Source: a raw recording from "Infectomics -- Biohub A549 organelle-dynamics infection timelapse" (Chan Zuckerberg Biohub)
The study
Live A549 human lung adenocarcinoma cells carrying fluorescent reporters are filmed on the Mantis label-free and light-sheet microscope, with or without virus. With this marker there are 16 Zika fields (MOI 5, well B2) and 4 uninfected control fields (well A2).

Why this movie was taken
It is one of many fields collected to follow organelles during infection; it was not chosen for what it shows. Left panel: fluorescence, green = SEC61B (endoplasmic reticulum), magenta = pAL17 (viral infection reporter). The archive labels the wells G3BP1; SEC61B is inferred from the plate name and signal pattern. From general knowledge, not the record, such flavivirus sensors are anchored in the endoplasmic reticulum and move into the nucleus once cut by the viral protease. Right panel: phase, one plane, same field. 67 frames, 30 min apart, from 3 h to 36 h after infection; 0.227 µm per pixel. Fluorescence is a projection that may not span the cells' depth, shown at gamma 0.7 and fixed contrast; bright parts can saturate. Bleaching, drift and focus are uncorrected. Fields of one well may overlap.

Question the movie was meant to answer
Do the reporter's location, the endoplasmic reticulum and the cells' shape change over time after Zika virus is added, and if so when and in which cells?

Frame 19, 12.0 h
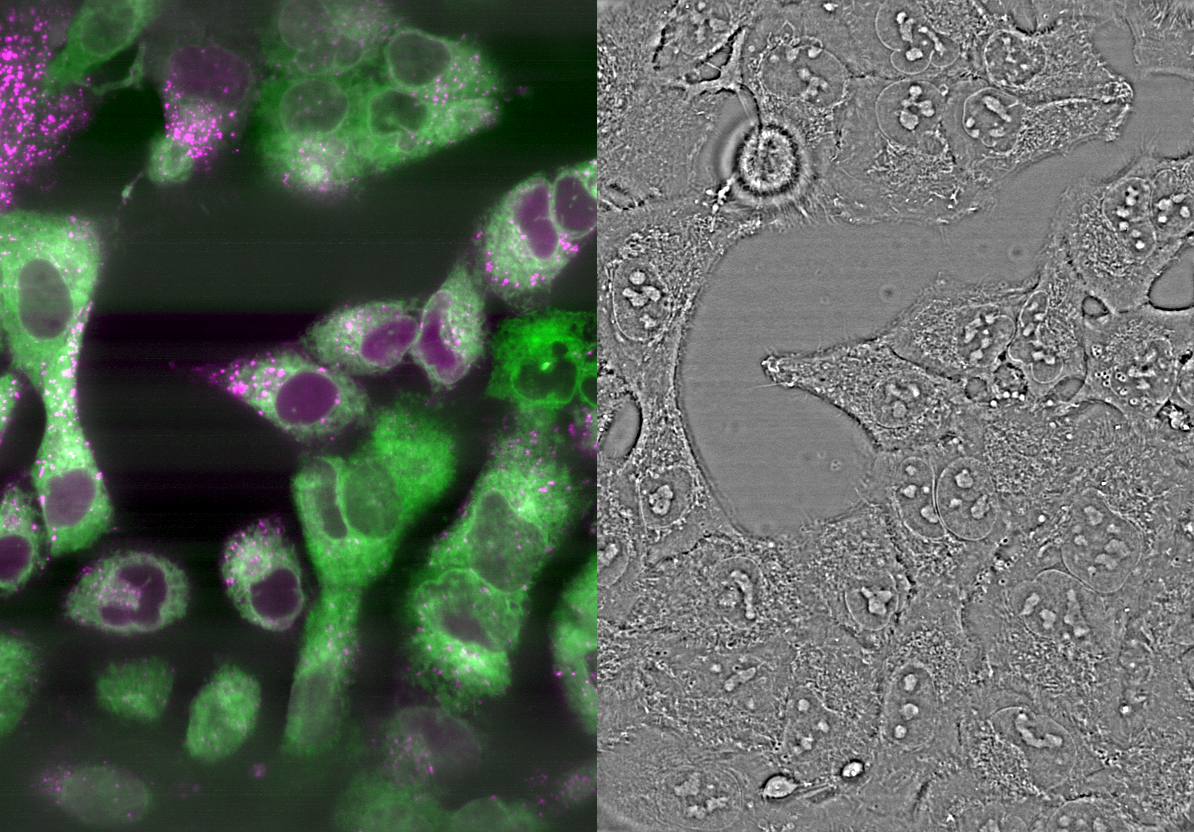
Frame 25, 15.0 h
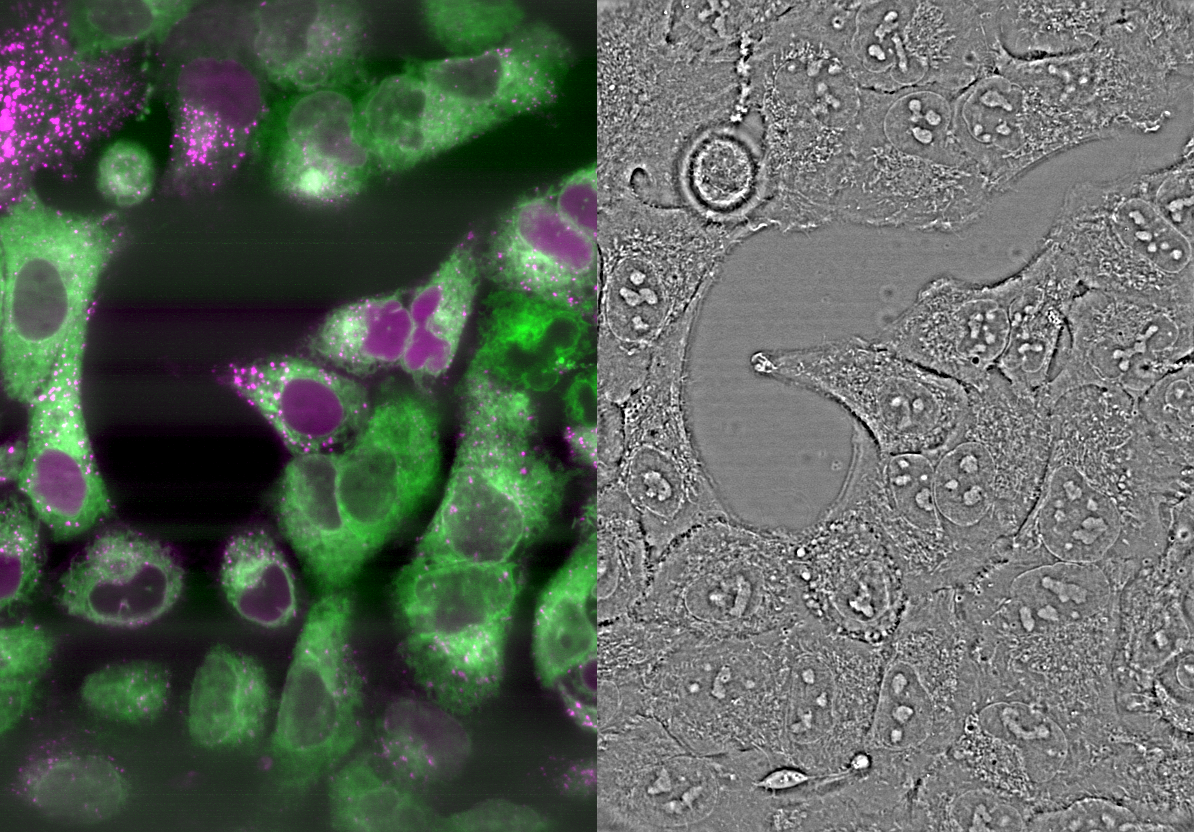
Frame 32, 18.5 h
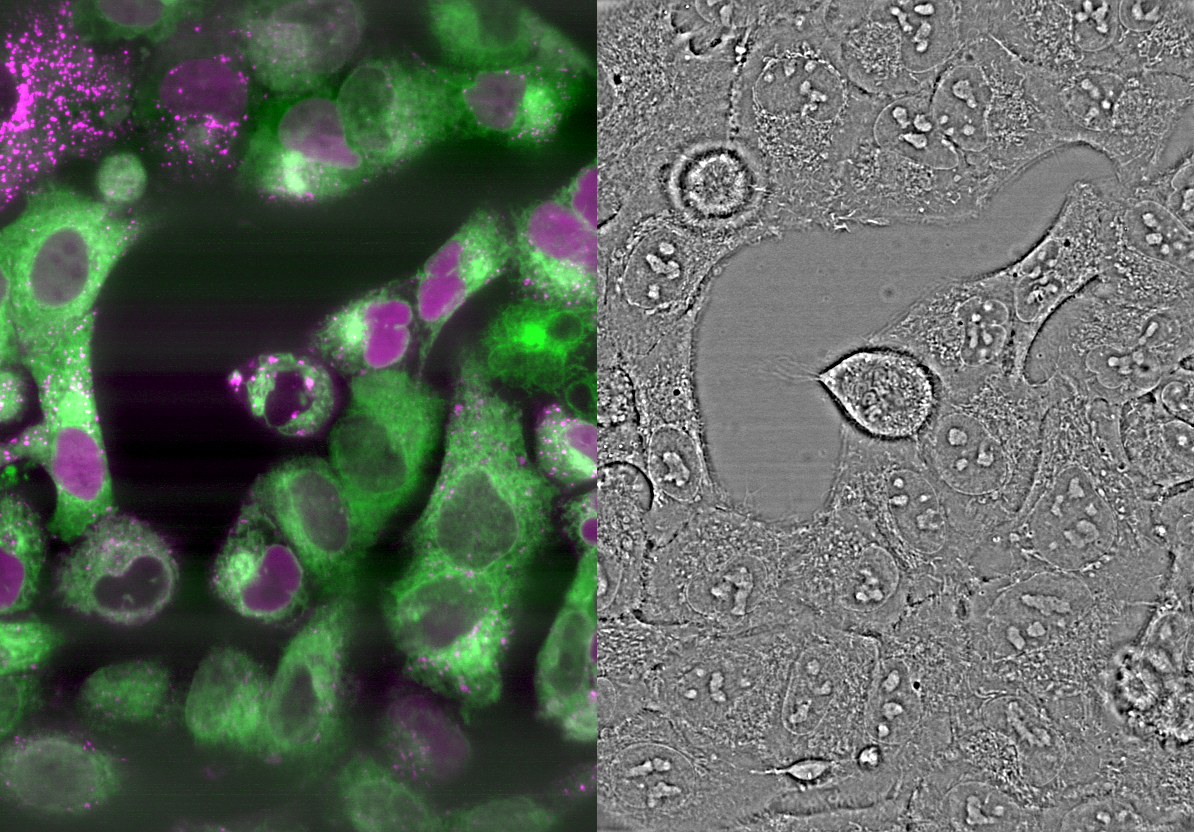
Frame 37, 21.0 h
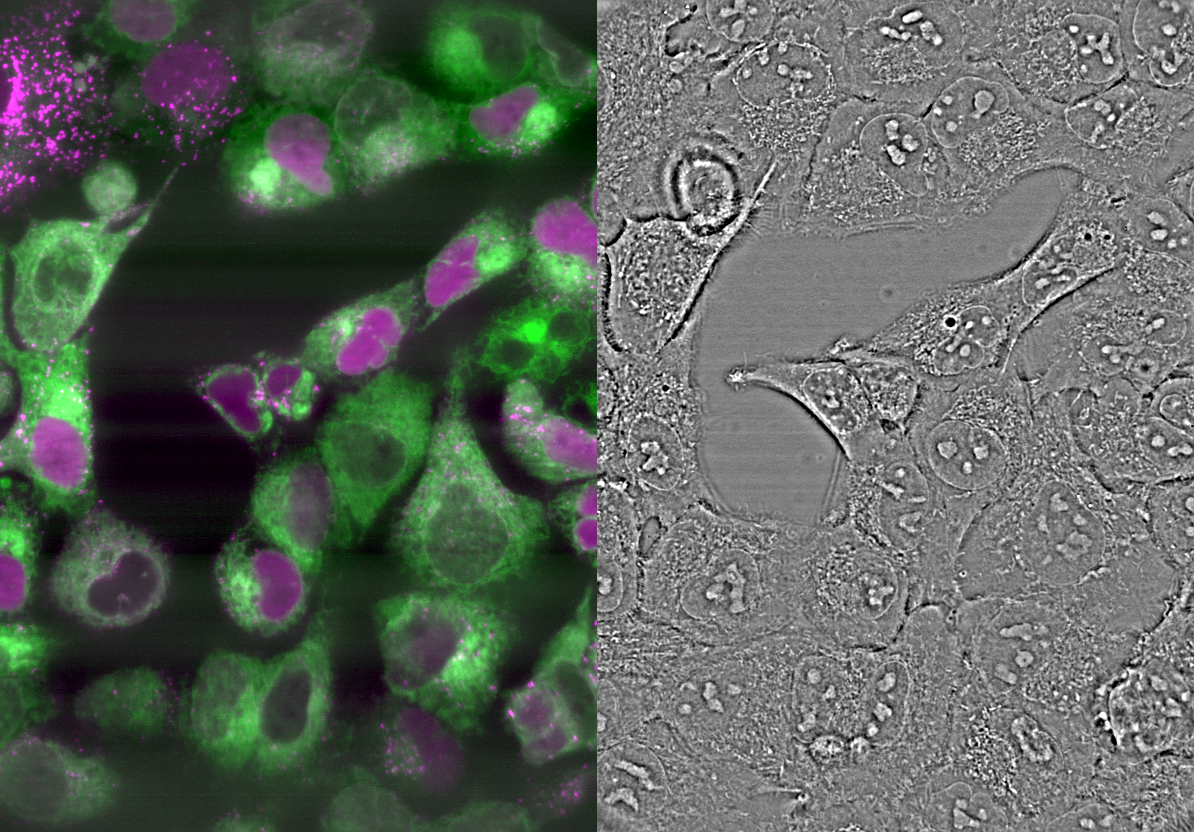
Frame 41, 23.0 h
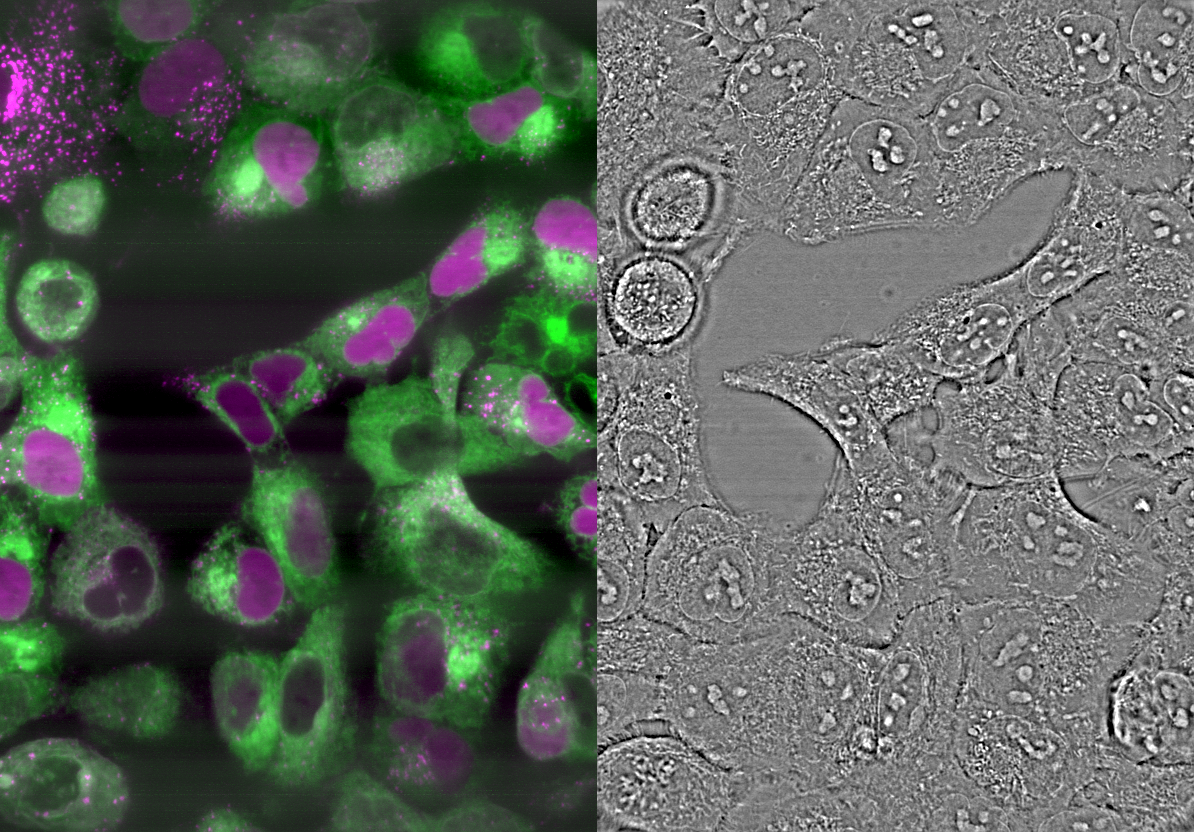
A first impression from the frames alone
Reporter appears to leave the ER as it fills the nucleus, while a dim cell keeps it on its ER. Frames: at 12-16 h the ER of later-filling cells carries reporter mixed with SEC61B. By about 21-28 h the same ER regions look nearly SEC61B-only while the nuclei are reporter-rich. The dim lower-left cell and its daughters keep a mixed ER signal to 36 h. Knowledge: moving an existing ER-anchored pool should lower the ER signal as the nuclear signal rises, whereas new expression should raise both. Inference: the paired loss and gain would be stronger evidence for cleavage than nuclear filling alone, and might reveal cleavage in cells whose nuclei start bright. Caution: rising SEC61B, saturation or bleaching could lower the apparent ratio without any reporter loss.

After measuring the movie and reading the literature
Viral sensor fades from ER, fills nucleus
In all six hand-tracked cells whose nuclei filled with the Zika infection sensor, the sensor also fell on the endoplasmic reticulum, as such sensors are built to do and as published work already shows; that the viral protease causes it here was not tested.

Two limits come first. Nothing here tests cleavage directly: there is no mutant sensor, blot or viral stain. Nor can I test whether ER loss equals nuclear gain, because the movies are projections with a gamma display and some saturation.

What is seen is firm in a small sample. Sensors of this kind sit on the endoplasmic reticulum (ER) until a viral protease frees them to enter the nucleus (general knowledge; pAL17's design is not in the record). In all six tracked cells whose nuclei filled, absolute ER reporter fell by 51-81% between about 12 and 36 h, and the fall survived different ways of removing bright puncta wherever these left enough pixels. The first reader's worry, that brighter SEC61B fakes the colour change, is therefore not the main cause. SEC61B-bright patches turn dim in the reporter channel, which also argues against bleed-through. In one of the six, SEC61B also halved, so thinning or focus may add to its loss.

Two tracked cells that did not fill lost less, 18% and 29%. The dim lobed cell still shows an ER network and nuclear rim at 36 h, but by one measure it lost 44%, close to the weakest filler. It keeps the pattern, not the full amount.

In a hand-scored late frame, median ER reporter was 11 in 41 filled cells from three infected fields, 16 in 13 unfilled cells there, and 20 in 24 cells from two uninfected fields. Ranges overlap, and the infected fields come from one well, the controls from another. ER-peak reporter fell 26-47% after 12 h in infected fields, against +7% and -17% in uninfected ones; from 3 h uninfected fields also fell 25-37%. Bleaching or dilution is thus real but cannot fill nuclei.

Display, projection and excerpting could change the sizes of these effects. They are unlikely to produce opposite changes in nucleus and ER of the same cells, in infected fields only.

Cleavage is the best inference. Lost synthesis with ER turnover may contribute and was not excluded. Half-filling of the nucleus preceded half-loss from the ER in five of six cells and followed it in the sixth, so a simple one-step transfer is not shown.

The nearest paper opened, PMC5850402, already reports near-complete nuclear translocation of an ER-localised reporter in Zika-infected A549 cells; FlavER, PMC9640912, shows the reporter separating from an ER marker in dengue infection. What remains is an ER-loss measurement and a check that pAL17 behaves as expected.

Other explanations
1. Bleaching or dilution as main cause (about 5%): little fall in uninfected ER peaks after 12 h, but 25-37% from 3 h; it can explain much of the dim cell's decline, not nuclear filling.
2. Synthesis shut-off and turnover of the ER pool with separate nuclear accumulation (about 7% as main cause, 20-30% as contributor): not excluded by anything measured.
3. Rising or saturated SEC61B (under 2%): affects colour and ratios; absolute red falls too.
4. Puncta inflating early ER values (under 2% as sole cause): the fall survives four puncta treatments wherever measurable.
5. Focus, ER thinning or projection change (about 3%): SEC61B halves in the lower-border cell, so part of its loss may be this; SEC61B did not fall comparably in the other five fillers.

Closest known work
PMC5850402 (opened in passages), nearest: ZIKV-NLS-GFP in A549, ER-colocalised (shown in Huh7), translocates in Zika infection, first seen at 8-9.5 h and nearly complete by 10-12.5 h; blot and dead-protease control. Same virus and cell line. Differs: no SEC61B; plots nuclear/total ratio and fraction of cells.
PMC9640912 (opened): FlavER in DENV-infected U2OS; reporter enters the nucleus while the ER marker stays, mock does not; by its caption Fig. 7 shows this separation. Plots reporter/ER within the nucleus.
PMC12336820 (opened in passages): FlavER follow-up, nuclear GFP with ER-retained mCherry, sheet v tubule substrates.
PMC7600424 (opened in passages): enterovirus version, nuclear/perinuclear ratio.
Left over: an explicit ER-loss trace beside SEC61B in the same Zika-infected cells, a quantification not seen in the passages read, not a new phenomenon.

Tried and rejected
Automatic filled/unfilled classifier: called 6-18 late patches in uninfected fields filled; discarded and replaced by hand scoring. Whole-field total reporter as mass balance: confounded by area, puncta, saturation and projection. Whole-field covariation slope: includes bright nuclei; repeated inside ER patches with a smaller effect. Strictest puncta mask: too few pixels in two cells, so its values for those cells are void. My earlier five-cell count omitted central daughter 2; it is now included.

